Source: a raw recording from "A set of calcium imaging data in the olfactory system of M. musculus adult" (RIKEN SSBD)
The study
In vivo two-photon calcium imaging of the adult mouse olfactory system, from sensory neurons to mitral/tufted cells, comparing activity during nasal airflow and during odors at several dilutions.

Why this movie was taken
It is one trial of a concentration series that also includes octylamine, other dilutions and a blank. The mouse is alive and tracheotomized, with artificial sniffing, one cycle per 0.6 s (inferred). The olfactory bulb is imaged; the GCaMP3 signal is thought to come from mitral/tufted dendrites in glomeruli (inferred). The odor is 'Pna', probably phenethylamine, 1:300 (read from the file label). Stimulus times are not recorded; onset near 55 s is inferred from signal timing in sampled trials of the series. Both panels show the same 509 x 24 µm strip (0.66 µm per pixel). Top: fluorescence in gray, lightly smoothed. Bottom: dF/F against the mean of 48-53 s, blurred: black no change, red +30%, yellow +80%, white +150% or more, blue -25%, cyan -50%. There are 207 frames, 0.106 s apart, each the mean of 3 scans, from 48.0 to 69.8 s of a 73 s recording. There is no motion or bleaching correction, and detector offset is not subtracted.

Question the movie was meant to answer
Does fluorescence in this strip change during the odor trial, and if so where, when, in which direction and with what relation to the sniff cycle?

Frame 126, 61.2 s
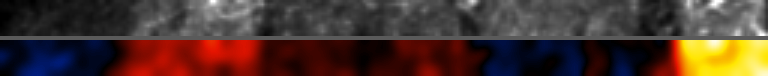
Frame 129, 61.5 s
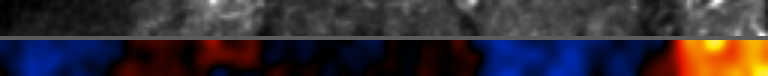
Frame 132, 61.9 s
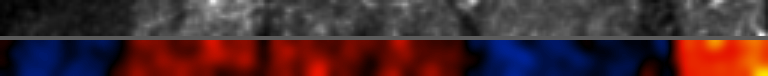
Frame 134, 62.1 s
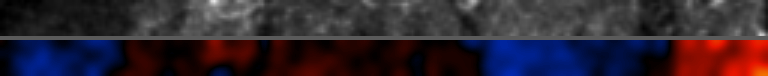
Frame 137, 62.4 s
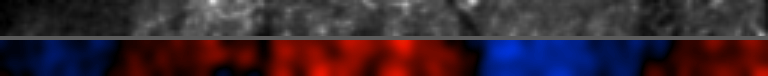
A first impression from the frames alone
One excited territory passes below its resting level while its stronger neighbour is still highly active. The frames show about 60% excitation at 55.8 s, troughs below the mean from 59.2 s while the neuropil beyond the gap is still above 120%, and a minimum near 18% low at 62.8 s that recovers over several sniffs. Falling odor alone would return it to rest, not below rest, while the neighbour holds. Inference: inhibition outlasting excitation, sensory adaptation that also removes airflow drive, or calcium-dependent hyperpolarization. The dip recurs at a weaker dose. A shift in depth could deepen the late part, because slow changes of about 10% occur in the blank.

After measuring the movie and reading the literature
Smell-excited patch undershoots mainly after odor ends
In both trials of one odor, one patch of a mouse's olfactory bulb that first brightened faded while the odor was probably still on and then, around its likely end, dropped for seconds below its usual level, whereas two other brightened patches did not clearly do so.

No cause can be established here: there is no sensory-axon imaging, pharmacology, varied odor duration, flow record or repeated trial. What can be counted is a sub-rest dip in 2 of 2 'Pna' trials, in 1 of 3 excited territories, in one mouse.

At 1:300 the patch before the dark gap reaches about +59% at 55.8 s and wanes fast. At 59-61 s its mean is back at rest (+0.003) while the neighbour beyond the gap is still at +109%. The first reader took the troughs of this period as sub-rest, but they equal ordinary pre-odor sniff troughs (-0.05); the baseline, averaged across sniffs, makes any trough look low. The lasting undershoot starts at 61.1-61.4 s, as the neighbour falls, bottoms at -18% at 62.8 s and recovers with a time constant near 2.3 s. It overlaps the still-elevated neighbour for about a second. It is an offset-related dip, with offset itself inferred.

The dip covers every pixel of the territory, spares the next one, which rises, and comes without lateral shift. It recurs at 1:900 with similar depth (-14%) and slower recovery. Scan averaging and blur cannot produce it. The blank is a real caution: without odor, the same territory falls by 0.095 at about the same time, two thirds of the 1:300 step, though only from a raised level to rest, and later drifts to -11%. Some of the depth, and the 1:900 tail, may therefore be flow switching or drift.

Sniff modulation in the patch is halved during the dip in both trials, suggesting loss of ongoing sniff-driven activity. The spatial support is weak: dip and baseline sniff amplitude match (r = 0.86 and 0.72), but both follow brightness, and correction leaves 0.66 and 0.48. Resemblance to octylamine suppression survives correction better (0.69, 0.64, against -0.03 for blank drift).

I favour waning sensory drive (about 40%), because decay is earlier at the higher dose and published dual imaging finds suppressed mitral/tufted calcium with reduced glutamate input (PMC8059884). Inhibition (about 30%) remains close, since octylamine suppresses the patch without exciting it. Flow switching or drift (about 18%) and after-hyperpolarisation (about 8%) follow. Territory B counts against any simple adaptation rule: strong sniff drive, clear excitation, no clear dip in 2 of 2 'Pna' trials, yet it falls below rest during odor in 2 of 2 octylamine trials.

Biphasic glomerular responses and airflow-driven basal activity are already in print. The source paper was not accessible. I score this as an ordinary example with its timing corrected.

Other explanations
1. Lateral or feed-forward inhibition outlasting excitation: about 30%. For: octylamine suppresses D from the first odor cycle and cuts sniff amplitude from about 0.04 to 0.003-0.013; after brightness correction the 1:300 dip still resembles that suppression (0.69, 0.64; blank drift -0.03); A is suppressed through both 'Pna' trials. Against: the dip deepens while the active neighbour E falls; at 1:900 D is still about -0.08 at 69.6 s. Octylamine suppression may be receptor-level.
2. Airflow or valve switching, slow state or baseline drift: about 18% as main cause, and probably contributing. For: D falls in the blank at about 61-62 s by about two thirds of the 1:300 step (0.095 vs 0.141), and C rises at about 61.7 s in 5 of 5 movies; D drifts to -0.11 late in the blank. Against: in the blank D only returns to rest at that time; octylamine trials go up (though an odor-offset rebound could mask a fall).
3. Calcium-dependent after-hyperpolarisation: about 8%. For: follows excitation. Against: 2 of 3 excited territories do not show it clearly, and D had been near rest for about 2 s before dipping at 1:300.
4. Depth shift, blood-volume darkening or other: about 4%. Against: confined to D and D2, structure stable, C rises. One plane, so not excluded.

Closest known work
Nearest opened: PMC8059884 (passages read), glutamate and calcium imaging on mitral/tufted dendrites. Same: glomeruli excited then suppressed (biphasic in 26/748 pairs), dynamics altered by concentration, suppressed calcium nearly always accompanied by reduced glutamate, possibly from sensory adaptation, receptor-level inhibition or loss of ongoing external tufted drive. Differs: 2-4 s odors, other odors and indicators; passages read do not describe a dip around odor offset against a sniff-driven baseline. Left as new: only this odor, timing and territory.
PMC13116878 (passages read): basal glomerular activity is partly airflow-driven and can decrease. No post-odor dip in passages read.
PMC4585128 (abstract and one passage): 30 s odor habituates later responses through reduced peripheral input; tests later pulses.
PMC11908152 (passages read): excitation and suppression rise together with dose; not about time course.
PMC6397952 (passages read): mitral/tufted cells signal concentration decrements; spikes, single-sniff steps.
PMC4672005 (passages read): adaptation resembles lower concentration.
PMC8127944 (opened, no match on terms). PMC4463813 (not opened): mitral after-hyperpolarisation. PMC6666444 (not available): peripheral adaptation at high concentration.

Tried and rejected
First and second colour decodes plateaued near +0.3 and were replaced by nearest-colour matching; dip values agree across decodes. Rejected: lateral motion, duplicated frames, strip-wide dimming. Weakened on re-check: the map match between dip and sniff modulation, largely shared with brightness, and the earlier statement that the blank has no fast event, since D falls there by 0.095 near the same time. A valve or flow step is not excluded as a contributor. Dose scaling not supported: cycle minima -0.15 and -0.14. A dip scaling with excitation or with resting sniff drive across territories is not supported (E, B).
Processing: each frame averages 3 scans (0.106 s), which cannot create a 3-5 s dip; the 4 um blur cannot create a 100 um territory; the mean-of-48-53-s baseline did create the apparent 59-61 s sub-rest troughs, because it averages over sniffs; unsubtracted offset makes true depth uncertain (-0.23 on gray scale).

